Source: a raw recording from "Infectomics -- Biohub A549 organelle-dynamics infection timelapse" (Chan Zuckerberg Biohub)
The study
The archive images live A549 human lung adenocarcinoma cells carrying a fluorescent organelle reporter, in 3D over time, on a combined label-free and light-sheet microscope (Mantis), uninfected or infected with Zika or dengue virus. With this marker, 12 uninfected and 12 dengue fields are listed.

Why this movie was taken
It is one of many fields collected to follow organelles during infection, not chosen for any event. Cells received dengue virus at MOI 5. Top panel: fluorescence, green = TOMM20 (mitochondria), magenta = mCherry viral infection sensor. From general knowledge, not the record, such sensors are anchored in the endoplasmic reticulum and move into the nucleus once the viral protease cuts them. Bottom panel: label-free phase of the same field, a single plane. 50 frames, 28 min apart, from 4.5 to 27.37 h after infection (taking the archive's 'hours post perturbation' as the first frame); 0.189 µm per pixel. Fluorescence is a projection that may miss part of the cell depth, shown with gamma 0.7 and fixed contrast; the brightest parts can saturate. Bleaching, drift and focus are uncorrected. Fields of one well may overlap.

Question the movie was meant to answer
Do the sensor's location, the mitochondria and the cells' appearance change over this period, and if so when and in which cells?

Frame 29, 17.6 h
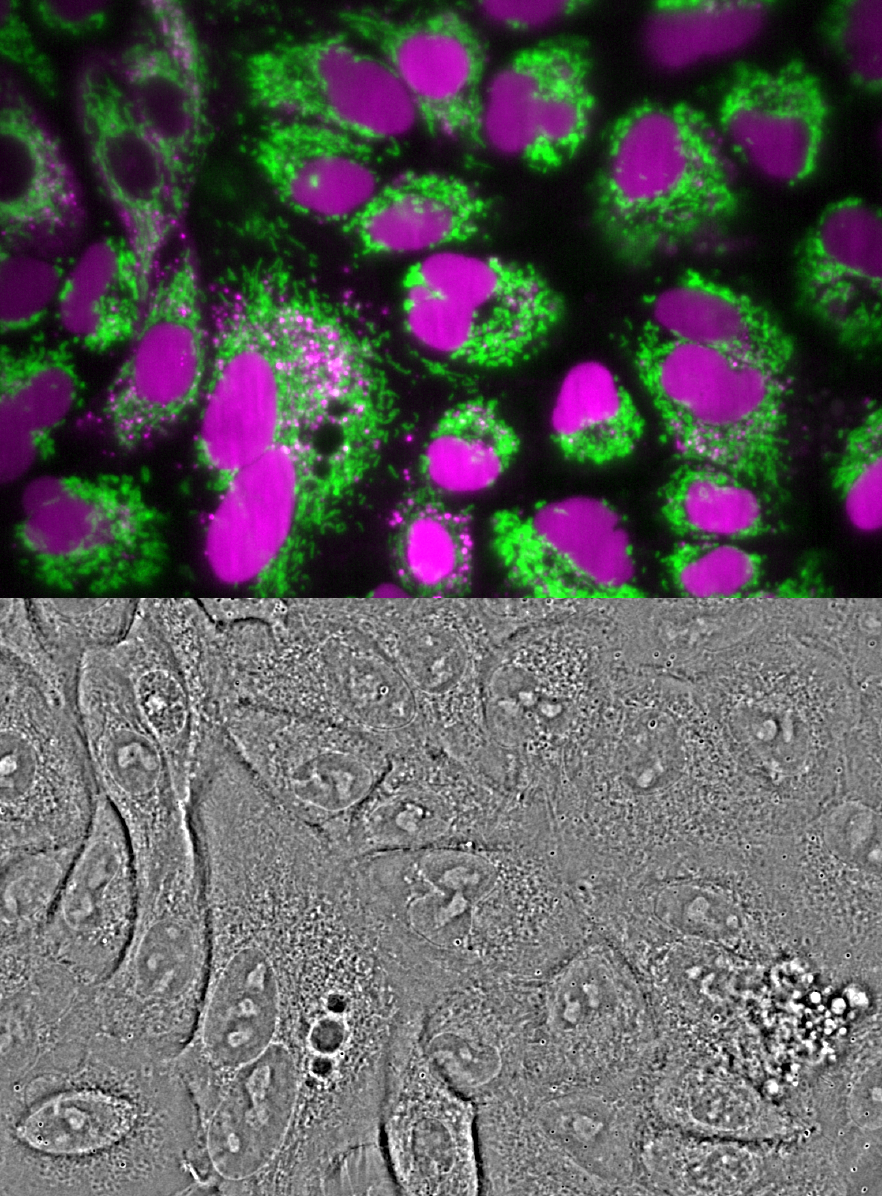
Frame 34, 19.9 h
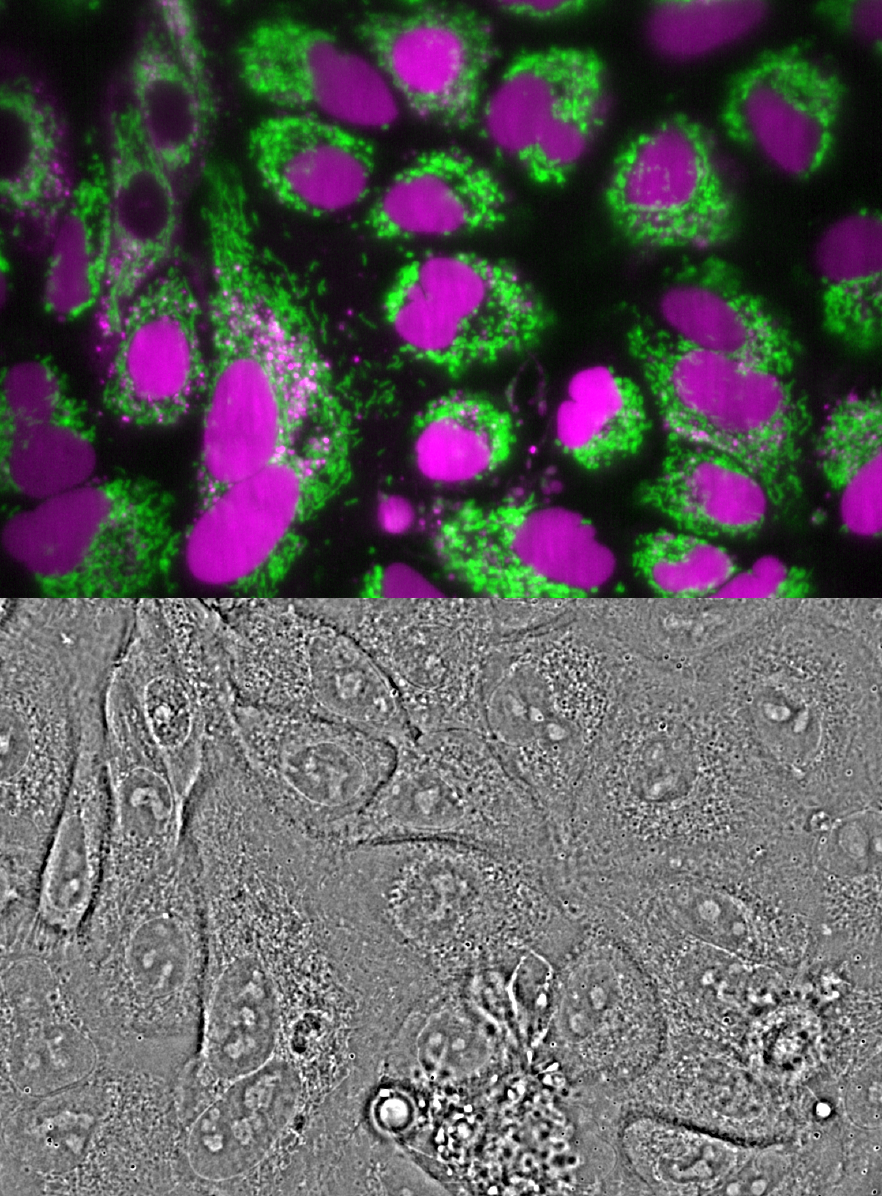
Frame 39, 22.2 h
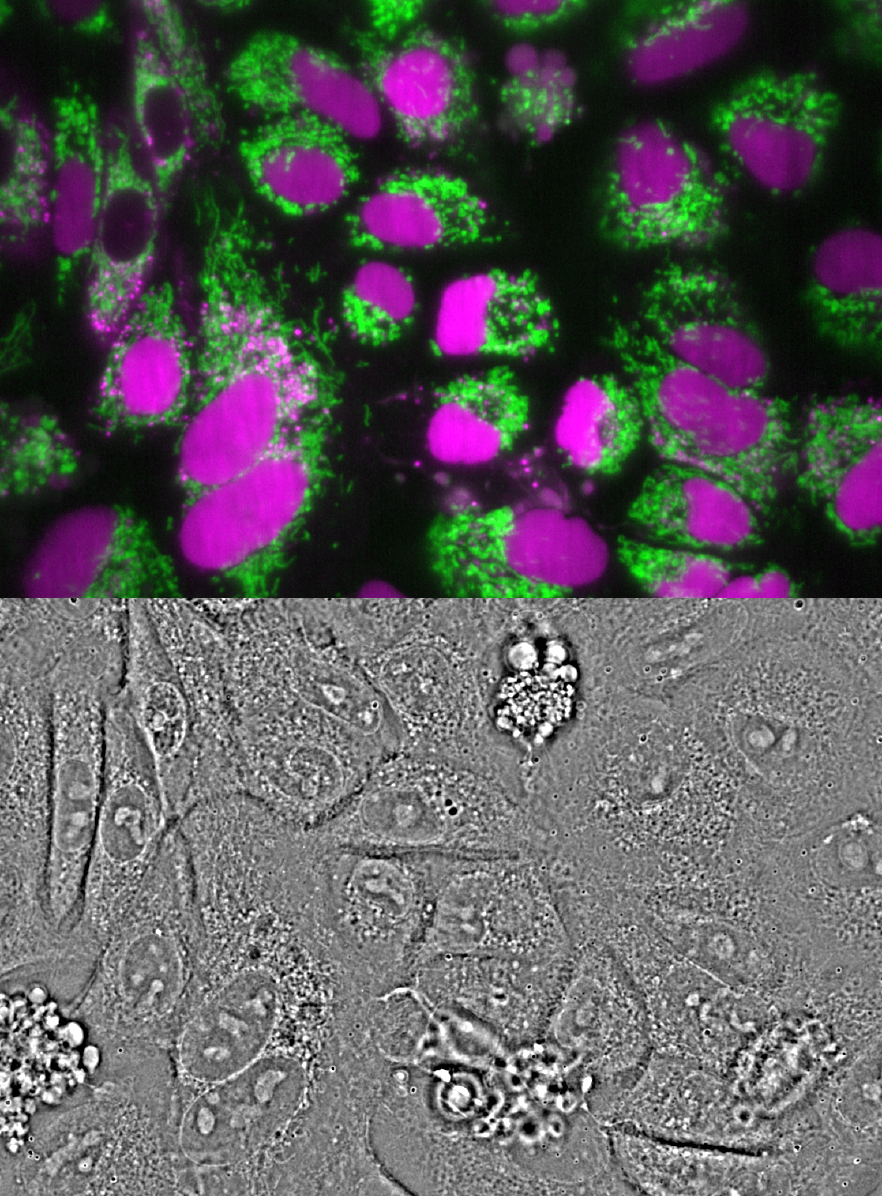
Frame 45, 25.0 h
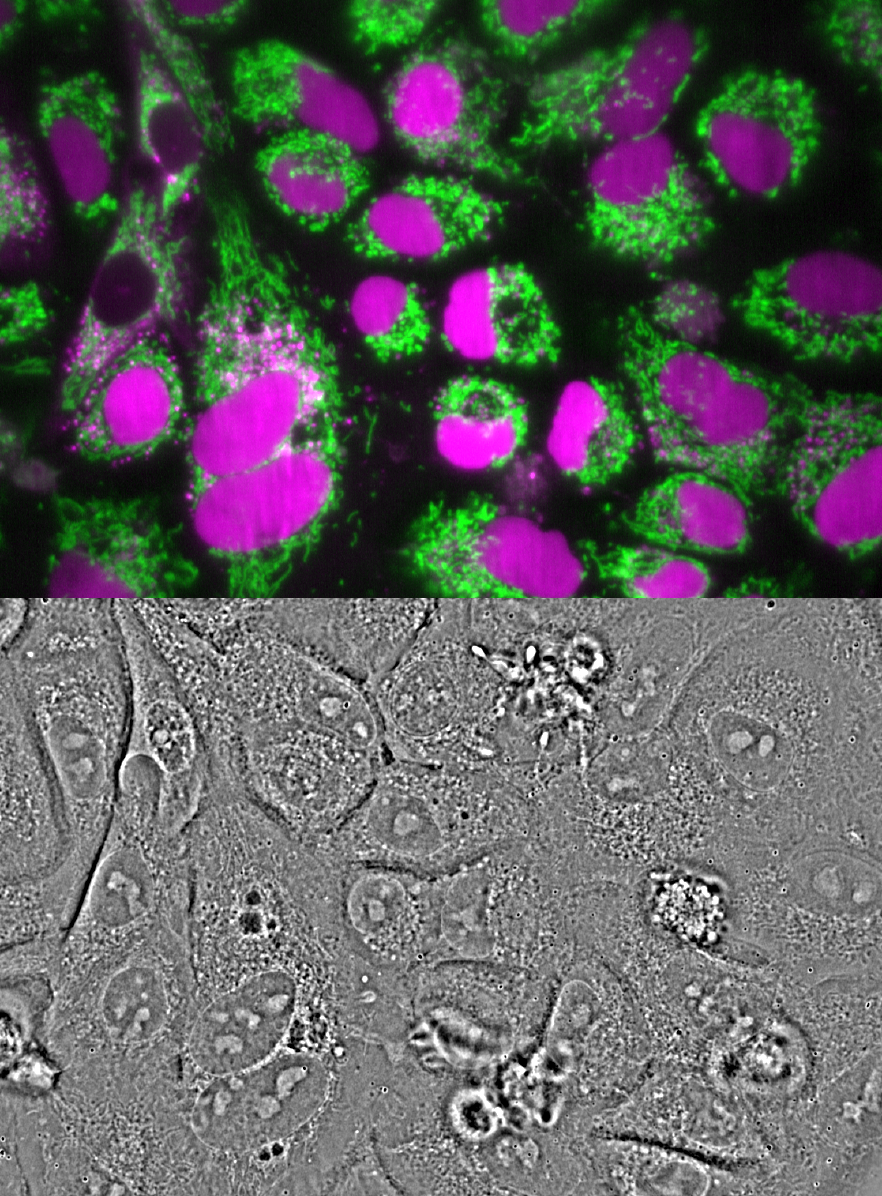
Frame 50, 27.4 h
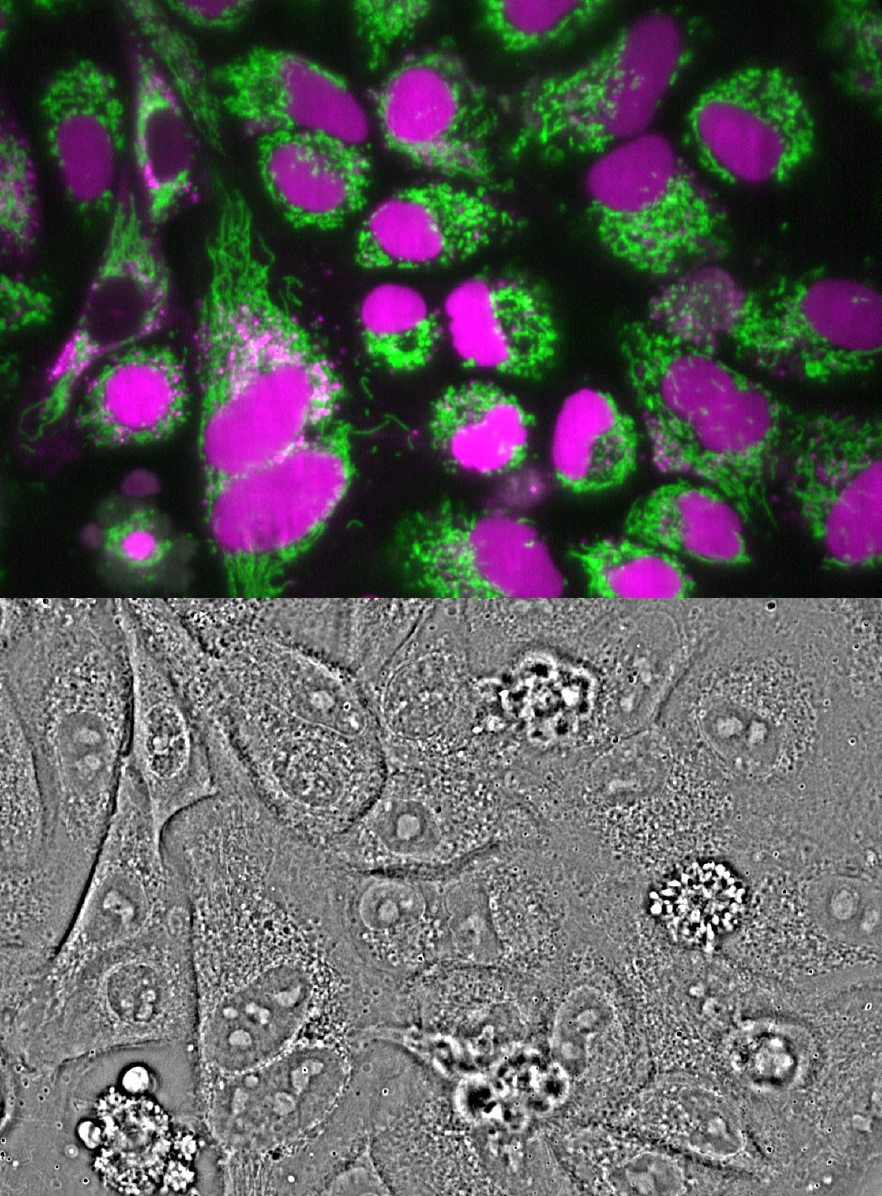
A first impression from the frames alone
Sisters that inherit soluble sensor become unequal within about an hour, and only the brighter one has a large TOMM20-poor compartment. Seen: the mother is positive and carries a TOMM20-poor zone before mitosis. At 20.8 h both daughters hold mCherry at roughly comparable levels. By 21.3-21.8 h the larger daughter has a much brighter nucleus, and by about 22 h a mitochondrial ring lies against its flattened nucleus. The smaller sister stays dimmer, with a round nucleus and cupped mitochondria, to 27.4 h. Established: a soluble protein dispersed at mitosis should be shared roughly by volume, so the sisters should start at similar concentration. Inference: the fast divergence suggests unequal inheritance of something that makes released sensor, such as protease-bearing replication membranes or uncleaved sensor, rather than of released mCherry alone. If so, the perinuclear compartment may be partitioned asymmetrically. Unequal import or cell thickness could also contribute.

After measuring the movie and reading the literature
Unequal sister nuclei after an infected cell divides
In one division of a dengue-exposed cell, both daughters began with the same cytosolic concentration of freed red sensor, but the nucleus of the larger daughter was already brighter at the end of mitosis and about 1.7 times brighter once the dye had gone back into the nuclei; the cause is untested.

The tests that would settle the cause could not be run: full-depth totals, cell and nuclear heights, unclipped intensities, DNA content, viral staining, and dividing uninfected cells with free NLS-mCherry. What follows describes one division, with eight others for comparison.

A dengue-exposed cell with freed sensor in its nucleus rounds up at about 20.4 h. At metaphase its mCherry fills the cell evenly. At telophase, 20.8 h, the cytosol of both daughters reads the same, 0.148 and 0.151, yet the nuclei already differ, 0.333 against 0.491. One frame later both cytosols are nearly empty and the nuclei read 0.55 and 0.85. The inequality the first reader saw is therefore real, but it does not arise after an equal start: it is present in the nuclei at telophase and grows as the shared pool is re-imported.

The simplest account is that the larger daughter received more of a mixed pool. It later has a larger outline and more TOMM20 signal, and rough volumes give similar totals at metaphase and telophase. Several measurements count against size as the whole answer. Telophase footprints are nearly equal and the signal splits only 40:60, while nuclear sums two frames later split 29:71. That shift needs a thicker small nucleus, a different import capacity, or some new release. Across divisions the larger nucleus was the brighter one in only 4 of 7.

The projection could have produced part of this. It does not conserve total signal through mitosis, may miss part of the depth, and clips about a quarter to two fifths of the bright nucleus. Clipping also weakens the best argument against unequal release, that the bright sister stays flat while the dim one climbs from 0.55 to 0.83. An earlier positive pair brightened too.

The claim that only the bright sister has a TOMM20-poor zone is overstated. The small sister has a small ringed hole, and the mother and neighbours have zones. I could not measure hole size reliably.

Five of nine divisions, in three fields of one well, reached a sister ratio of at least 1.3; unrelated positive nuclei differ by a median 1.3-1.5. In one of nine, other5 frame 18, the ratio widened from 1.37 to 1.7, the best opening for unequal release, but its dim sister is flatter.

The archive has no paper. The nearest paper opened describes the same kind of sensor, without sister analysis in the passages read; unequal daughters are known outside infection. What remains new is a small description, not a mechanism.

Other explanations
1) Nuclear thickness, cell height or projection coverage exaggerating or producing the difference (about 22%). For: the 40:60 to 29:71 shift after telophase; in other5 f18 the bright sister is compact and the dim one spread. Against: in the target the brighter nucleus is also the larger one in area. 2) Different nuclear-envelope reassembly, import or chromosome content after division of a cell with a two-lobed nucleus (about 15%). For: nuclei unequal already at telophase with equal cytosol; lasting area ratio about 1.45. Against persistent import failure: residual cytosol equally low. 3) Unequal inheritance of protease-bearing membrane or uncleaved sensor, the reader's idea (about 10%). For: the share of the large sister rises after telophase; in other5 f18 the ratio grows 1.37 to 1.71. Against: the jump coincides with emptying of an equally concentrated cytosol, and later the dim sister gains; but clipping hides any slow rise in the bright one, so this is not excluded. 4) Bleaching, drift or display scaling as the cause (about 3%): sisters share each frame and the other nuclei are stable.

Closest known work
Nearest opened: PMC9640912 (FlavER; passages read): same class of sensor, an ER-anchored fluorescent protein with NLS freed by dengue protease, nuclear signal rising from about 8 h in single U2OS cells; the passages read show no sister-cell analysis. PMC7619237 (passages read): rounding in mitosis favours equal-sized daughters and equal sharing, and daughter-size asymmetry accompanies unequal inheritance in endothelial and mesenchymal-like cells; no virus, and the target cell did round up. Left as new: only the description of unequal sister nuclei with this sensor in dengue-exposed A549 cells. Abstracts only: PMC8491657 (sibling nuclei of different size in fly neural stem cells), PMC12706016 (unequal mitochondrial inheritance), PMC12440036 (nuclear pore reassembly after mitosis), PMC5697845 and PMC11203561 (other protease-release sensors). Searches on viral sharing between daughters returned no flavivirus sister-cell study.

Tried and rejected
Automatic TOMM20-hole area missed visible holes, then included gaps between cells. First split of the telophase sisters merged neighbours; replaced by a hand-placed dividing line, so the split depends on that line. Reading summed projection signal as total mCherry: unsafe, because the mother's nuclear sum (about 3580) falls to about 1970 at metaphase. Random pairs of positive nuclei differ by a median ratio of 1.3-1.5, so 1.7 is not extreme for the population, though it is about the largest among the sisters measured. Counting bright objects in uninfected movies (2-6 per frame) cannot tell dense ER sensor from nuclei. Pairs other3 f32-34 (edge, stripes, sampling point missed a nucleus) and other5 f16 (one early value, 1.04) were not counted. My first report gave a 37:63 telophase split from rough outlines; with the measured masks it is about 40:60.

